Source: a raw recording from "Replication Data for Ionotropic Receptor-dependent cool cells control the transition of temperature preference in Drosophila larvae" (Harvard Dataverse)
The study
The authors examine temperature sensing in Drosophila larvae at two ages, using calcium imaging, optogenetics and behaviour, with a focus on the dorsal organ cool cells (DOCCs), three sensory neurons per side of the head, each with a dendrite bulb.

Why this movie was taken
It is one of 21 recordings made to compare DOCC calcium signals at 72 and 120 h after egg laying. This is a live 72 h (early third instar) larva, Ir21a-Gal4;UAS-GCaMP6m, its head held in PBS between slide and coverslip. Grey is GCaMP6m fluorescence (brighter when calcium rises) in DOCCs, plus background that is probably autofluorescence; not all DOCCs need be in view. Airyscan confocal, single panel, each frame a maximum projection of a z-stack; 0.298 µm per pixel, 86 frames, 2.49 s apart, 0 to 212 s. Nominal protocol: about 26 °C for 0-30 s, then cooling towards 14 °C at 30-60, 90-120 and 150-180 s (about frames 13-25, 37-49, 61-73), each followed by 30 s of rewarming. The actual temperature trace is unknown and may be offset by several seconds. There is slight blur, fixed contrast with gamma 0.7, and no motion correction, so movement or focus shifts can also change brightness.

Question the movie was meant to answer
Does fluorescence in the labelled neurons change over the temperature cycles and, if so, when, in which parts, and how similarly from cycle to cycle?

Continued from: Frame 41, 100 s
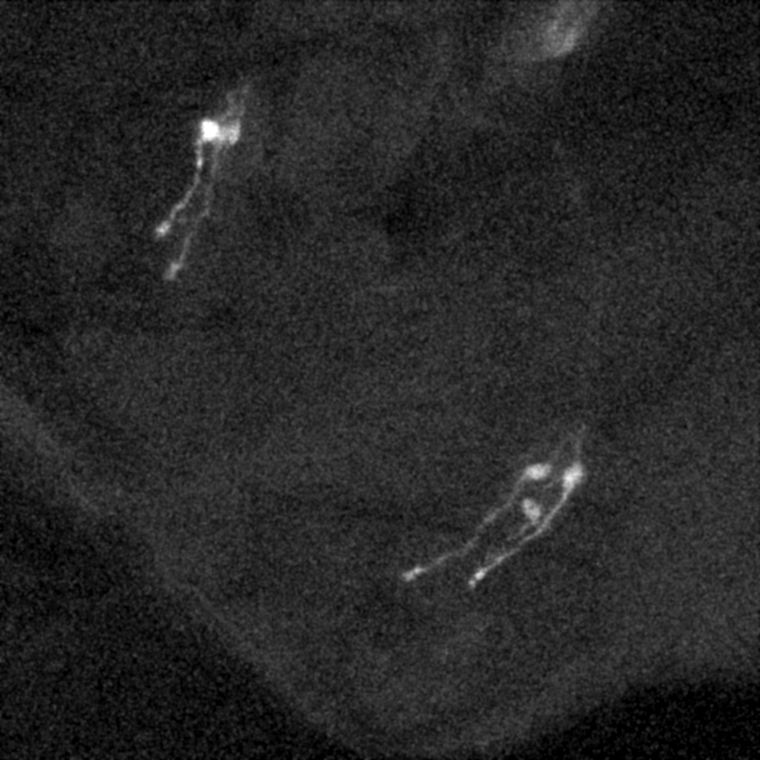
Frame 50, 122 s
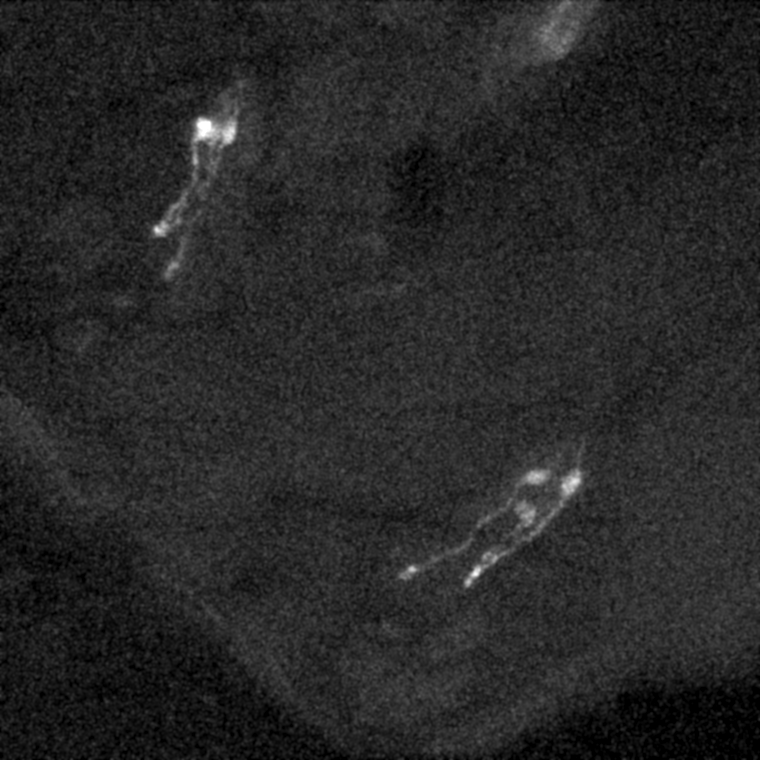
The cool cells hold their second calcium response through the rest of the nominal cooling period. All five visible somata stay well above their dim state at 90 s, with a gradual sag in the spaced cells but no coordinated fall by 122 s, so calcium entry probably continues nearly to balance extrusion for over 20 s, as in cycle one. Nominal rewarming has only just begun, too recently to expect a clear GCaMP6m decline given the earlier lag. In the compact pair, the dimmer soma gains slightly on its neighbour by 122 s, though clipping and movement limit that comparison.

Of the paired bulb spots, the inner one brightens again at about 107 s and stays bright, while the outer one remains dim until about 115 s and recovers by 122 s. Recovery while cooling continues again argues against local adaptation as the cause of the dip.

At 122 s the third cell's shorter dendrite ending reappears in the spaced group, as does the third ending opposite, together with the faint forward spots. The same set appeared at 62 s, so the head probably shifts in focus with each temperature cycle, rather than these cells being recruited late.

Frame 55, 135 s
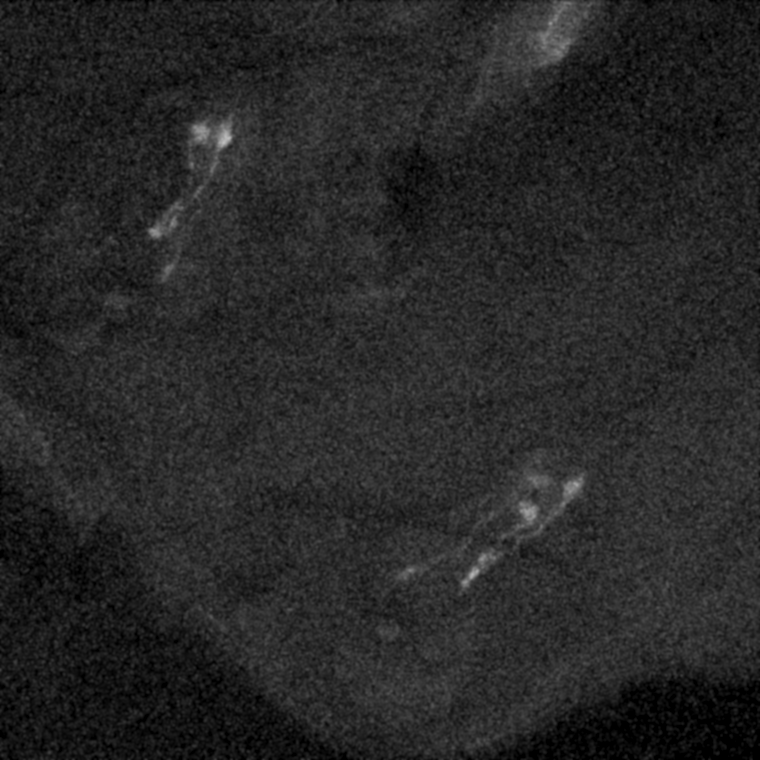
The cool cells begin switching off again, at about the same delay after nominal rewarming as in cycle one. Their somata stay near plateau until about 127 s, then the calcium signal falls progressively from 130 to 135 s, probably because warming closes the Ir21a-dependent conductance while extrusion continues.

The order repeats too. In the compact pair, the soma that was brightest falls first and is dimmer than its neighbour by 135 s, just as at 75 s, and its dendrite shaft fades while the neighbour's stays traceable. This may mean the cell has its own shut-off timing or clearance rate. Among the spaced cells, two somata dim, one of them strongly along with its dendrite, while the third soma holds and the paired bulb spots stay visible.

The deep glow and forward spots sharpen again, so a focus shift that recurs each cycle could produce part of this repeated pattern. It less easily explains the dimming on both sides, which favours a real calcium fall.

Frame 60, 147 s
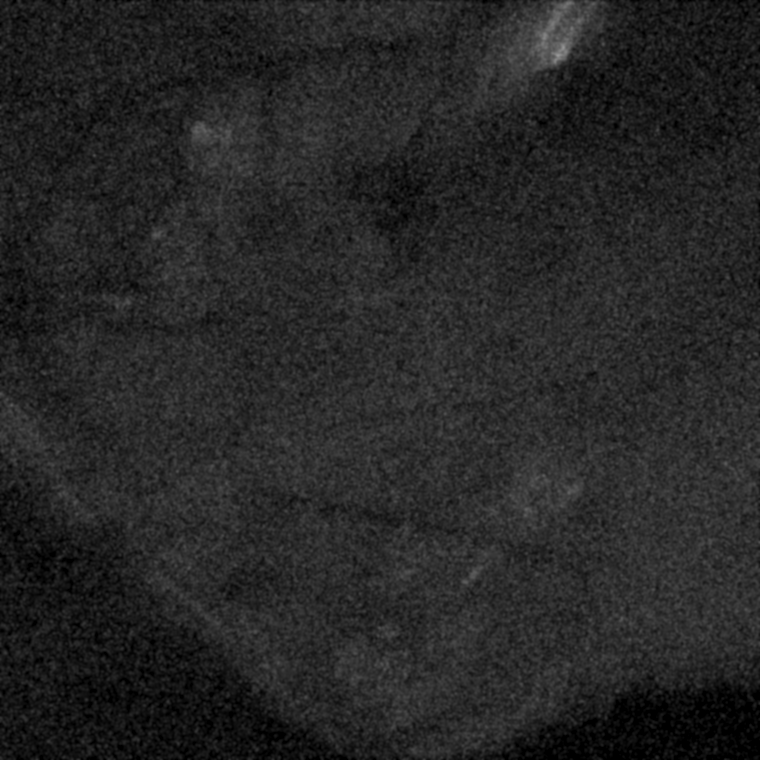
The cool cells complete their second shut-off, with all five visible somata losing calcium together from 135 to 142 s and then levelling off near the detection limit by 145 to 147 s. Warming has probably closed the Ir21a-dependent conductance, letting extrusion and indicator decay run their course. The four somata visible before the first cooling again end well below that starting level, as at 90 s, which supports warming suppressing tonic activity. The brightness of each whole group also falls below its start, so simple blurring is unlikely to account for it, although signal leaving the imaged depth could contribute.

In the compact pair, the neighbour that was brighter at 135 s falls to match by 137 s, and the soma that dimmed first is now the last one detectable. That cell was also the brightest before cooling, so it may simply hold more indicator.

The shafts vanish before the endings. The paired bulb spots persist as a faint streak close to their brightness before the first cooling, so the bulbs have returned to rest rather than kept responding. The forward spots and deep glow persist, so defocus alone explains the loss poorly.

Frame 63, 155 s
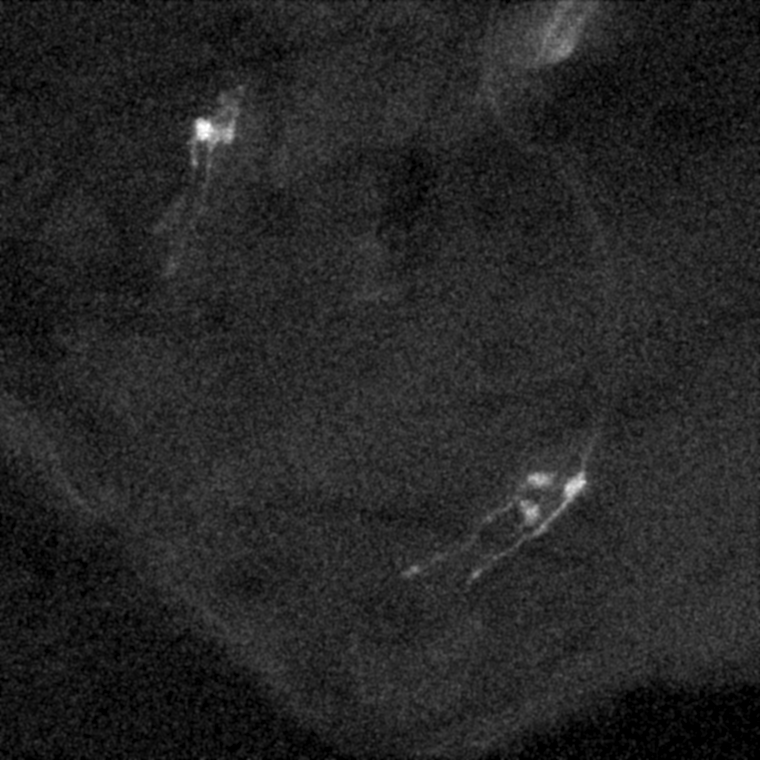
The cool cells switch on for a third time. All five visible somata stay near their floor through 152 s, then GCaMP6m jumps within one frame interval in the somata, nearby dendrites and axons. Cooling probably reopens the Ir21a-dependent conductance, letting depolarisation spread calcium entry through each cell. The three onsets are about 62 s apart, so the response tracks the thermal cycle reliably, but it is weakening: four of the five somata start lower than at the second onset, most clearly the dimmer cell of the compact pair. The brightest soma is the exception.

The compact pair is therefore unequal from the start this time, so its near-equal start in cycle two was not typical. In the spaced group two dendrite endings brighten a little, whereas the opposite endings remain faint.

At 152 s the axon strands behind both groups are already sharp while the somata are still at their floor. Thin processes can load with calcium sooner, but each frame combines planes collected in succession, so axons imaged late in the stack could catch an onset that the somata, imaged earlier, just missed. A focus shift could also help. At 155 s the spaced group's strand again continues into the faint arc toward the deep glow seen in the first two cycles, consistent with a route to the brain.

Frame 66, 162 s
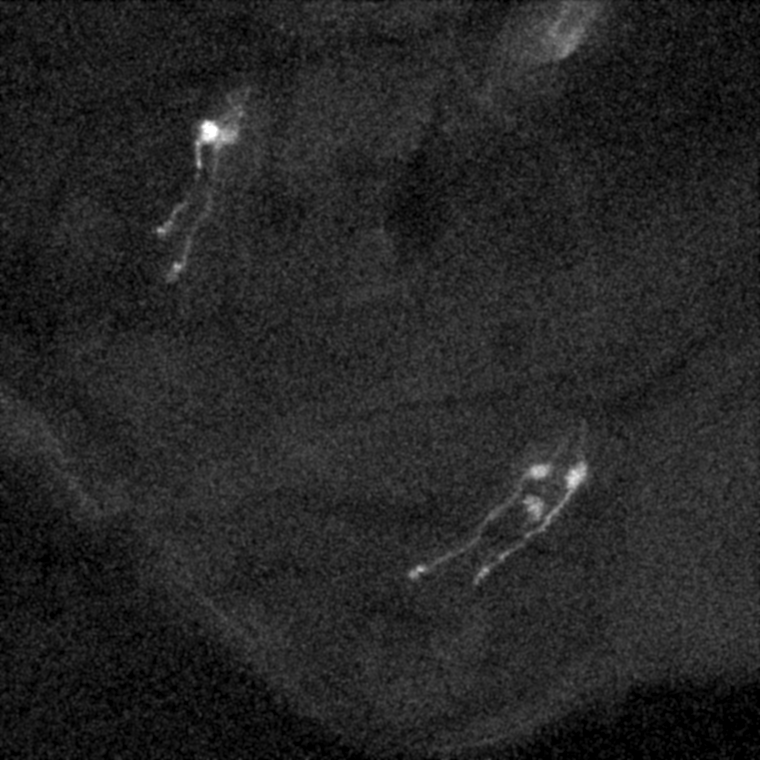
The cool cells carry their third response out to the dendrite tips, then settle into a plateau. From 155 to 157 s the compact group's faint dendrites become continuous and their endings brighten clearly, while most somata change little. This one-frame lag behind the somata repeats cycle two. Strong calcium entry at the bulbs could explain it, but scan order within the stack or the shifting head could too, so it does not show that the bulbs respond later.

By 162 s all five visible somata remain bright without a further coordinated rise, so entry and extrusion are probably near balance again. The plateau is the lowest of the three in the four somata that are not clipped, and the compact pair stays unequal, with one soma near the display limit.

The paired bulb spots in the spaced group are much weaker than before, at about half their brightness at this stage of cycle two, and the outer spot is barely visible. Their soma stays bright and the neighbouring cell's bulb is about as bright as in cycle two, so either this bulb responds less or, more probably, it lies partly out of focus. The axon arc fades by 162 s while its somata hold and the deep glow softens, so it more likely left focus than lost calcium.

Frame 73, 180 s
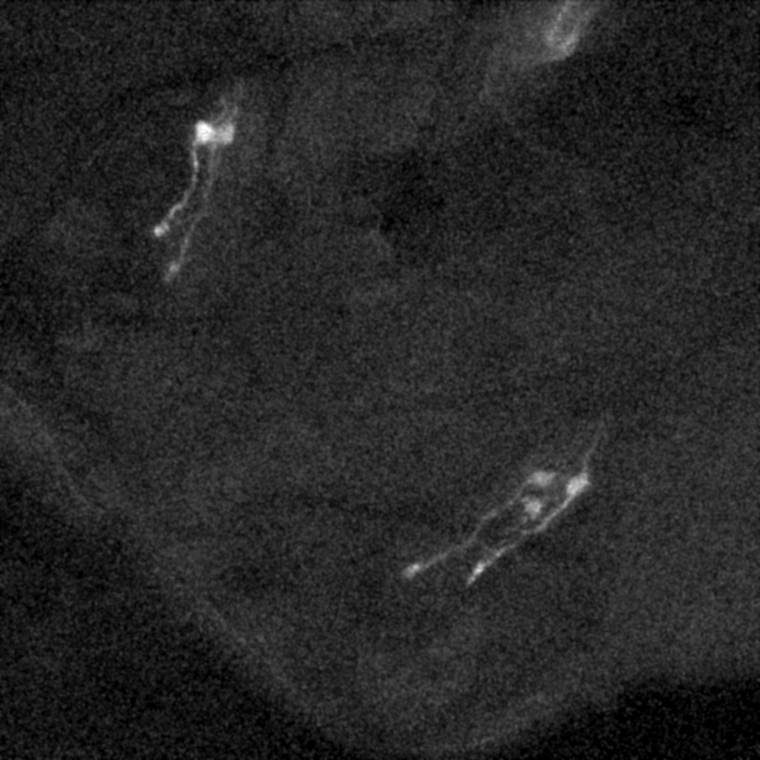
The cool cells sustain their third calcium response to the end of the nominal cooling period. All five visible somata remain well above their floor at 152 s, with no coordinated fall or second rise, so calcium entry has probably stayed close to extrusion for about 25 s, as in the first two cycles. Two of the spaced somata sag gradually, most clearly by 180 s, resembling the slight decline near 55 s. Mild adaptation, slower cooling or focus drift could each explain this.

In the compact pair, the dimmer soma gains on its neighbour by 180 s, as it did near 122 s, although clipping still limits that comparison. The brighter cell's dendrite also becomes continuous to its ending, and on the other side the ending of the brightest spaced cell strengthens. These late gains do not match the somata and arrive as the deep glow sharpens, so a recurring tissue or focus shift is likelier than new calcium entry at the bulbs.

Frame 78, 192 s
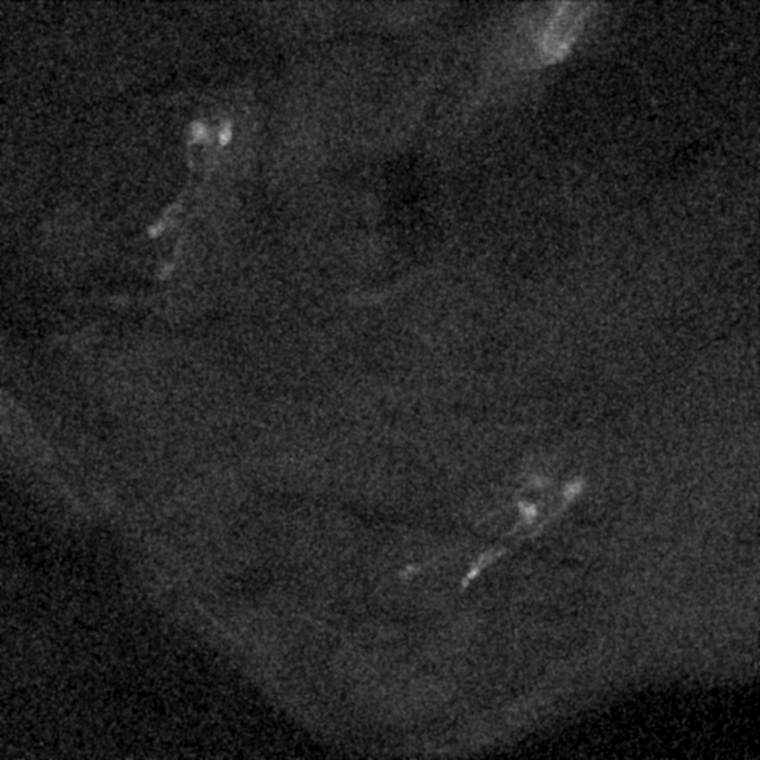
The cool cells begin their third shut-off about 7 to 10 s after nominal rewarming starts, slightly sooner than in the first two cycles. Their somata stay well above floor through 187 s, then lose GCaMP6m signal on both sides at 190 and 192 s, probably as warming closes the Ir21a-dependent conductance and extrusion outpaces entry. Because the onset came slightly later and the fall slightly sooner, this response lasts about 35 s at half height in the earliest cells to fall, against about 45 and 40 s before.

The order of decline repeats. In the compact pair, the brighter soma drops below its neighbour by 190 s, as it did by 75 and 135 s. In the spaced group, one soma almost disappears with its dendrite, another dims, and the anterior third soma, the probable B-type cell, holds and becomes the brightest. So one cell on each side falls about 4 to 6 s after the earliest, for the third time. Three repeats on two sides point to cell-specific shut-off timing, and slower B-type kinetics would fit, with a hidden B-type cell possibly contributing to the late compact soma. A focus shift locked to temperature remains possible, since the deep glow sharpens again.

Dendrite shafts and axons fade before the endings, again suggesting residual signal in the bulbs rather than continued transduction.

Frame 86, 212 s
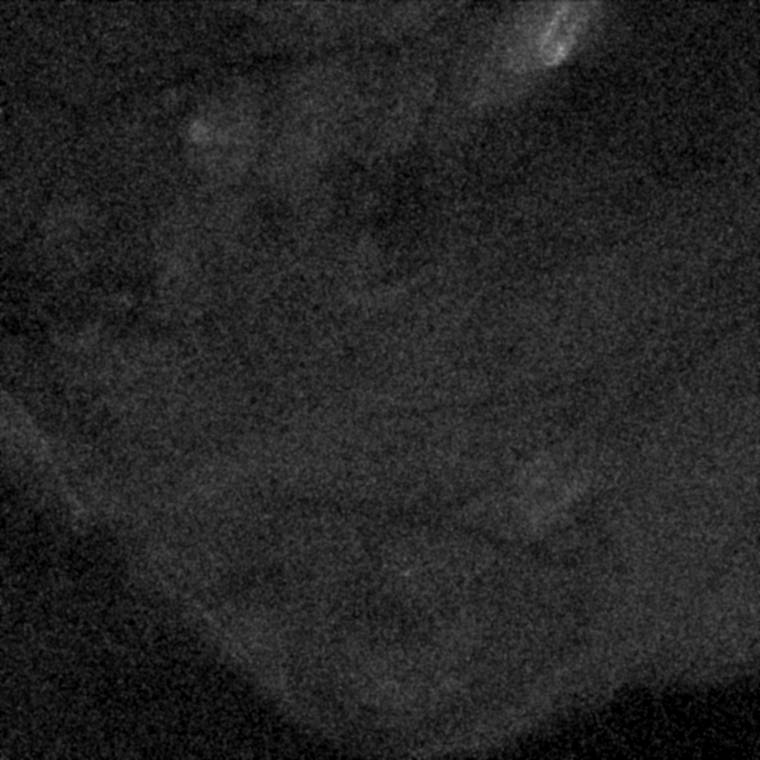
The cool cells complete their third shut-off and stay off to the end. All five visible somata lose GCaMP6m signal between 192 and about 202 s, then remain near the detection limit, as expected if rewarming closes the Ir21a-dependent conductance and extrusion clears the remaining calcium. The deep glow stays bright and structured, so general bleaching or complete defocus explains the loss poorly.

The shut-off repeats cycle two in detail. In the compact pair, the soma that dimmed first is again the last detectable, and the spaced group's bulb signal outlasts its shafts as a faint streak before fading to a speck by 212 s, supporting slowly clearing residual signal rather than continued transduction.

The four somata that were visible before cooling end every shut-off below their starting level, consistent with warming suppressing tonic activity, though haze around both groups suggests some defocus and the indicator may have bleached. The third spaced soma was undetectable at the start as well, so it shows no such drop. Recording stops before a fourth onset would be due at the roughly 62 s spacing, so this movie alone cannot separate temperature driving from an internal rhythm; the nominal timing favours temperature.

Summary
Dorsal organ cool cells turn falling head temperature into depolarisation and calcium entry. Other work records Ir21a-dependent depolarisation in the dendrite bulb (PMC5052030), from which excitation should spread to the soma and axon.

Here the cells held a modest, steady calcium level until 27 s. At 30 s GCaMP6m rose within one frame interval in cells on both sides of the head, and a third soma in the spaced group became clear by 32 s. Five somata then stayed bright, sagging slowly, until about 67 s, probably because calcium entry nearly balanced extrusion. Signal fell clearly from 70 to 75 s, several seconds after nominal rewarming, and reached a floor by about 90 s.

The cells repeated this rise, plateau and fall twice, with onsets at 92 and 155 s, declines from about 130 and 190 s, and floors by about 147 and 202 s. They stayed off to 212 s. Fast onsets and slower declines fit rapid calcium entry followed by gradual warming, clearance and indicator decay.

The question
Yes. Fluorescence changes in the labelled neurons in all three cycles. It rises at 30, 92 and 155 s, near each nominal cooling start, and falls about 7 to 15 s after nominal rewarming. Somata, dendrites and endings all brighten. The axons do too: a thin arc toward the brain stands out from the background soon after each onset, and at 152 s the axons sharpen one frame before the somata.

The pattern repeats closely, but the response shrinks. In the four somata that were not clipped throughout, the third plateau is about a quarter to a half below the first, and time at half height shortens by about 3 to 6 s per cycle. Surrounding tissue dims by only about 14%, so general bleaching is unlikely to explain all of this.

The movie clearly shows a repeated response (compare 27 with 30 s, 90 with 92 s, 152 with 155 s, and the floors at 147 and 212 s). It only partly answers where calcium rises first, because the planes of each frame are collected in succession over up to 2.5 s. Without a temperature trace, it cannot give thresholds or prove that temperature drives the cycles.

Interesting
1. Four somata end each rewarming well below their level at 0 to 27 s, while the bulbs in the first two cycles only return to rest. Warming may suppress tonic activity, or calcium may undershoot after strong stimulation. Moderately confident: the summed brightness of each group also drops, but some defocus and bleaching remain possible, and of two other 72 h larvae one showed the drop and one did not. A co-expressed calcium-insensitive red marker with a temperature trace would test it; warming without prior cooling would separate the explanations.

2. Each response is weaker, starts slightly later against the nominal protocol and ends sooner. The cells may desensitise, or the head may stay warmer with each cycle; indicator bleaching and focus drift could lower the signal but less easily shift its timing. The trend is secure, its cause is not. A thermocouple trace at the head, with repeated identical ramps and cooling steps held constant, would separate these and show whether the plateau follows continuing cooling or absolute cold.

3. One cell on each side, the neighbour in the compact pair and the anterior soma of the spaced group, falls about 4 to 6 s after the earliest in all three shut-offs. The anterior soma has the shortest dendrite and is probably the B-type cool cell, which other work describes as slower (PMC11459462); a hidden B-type cell may contribute to the compact one. Moderately confident in the timing, less in the identity, because focus shifts recur each cycle. Fast volumetric ratiometric imaging with a cell-type marker during controlled ramps would test this.

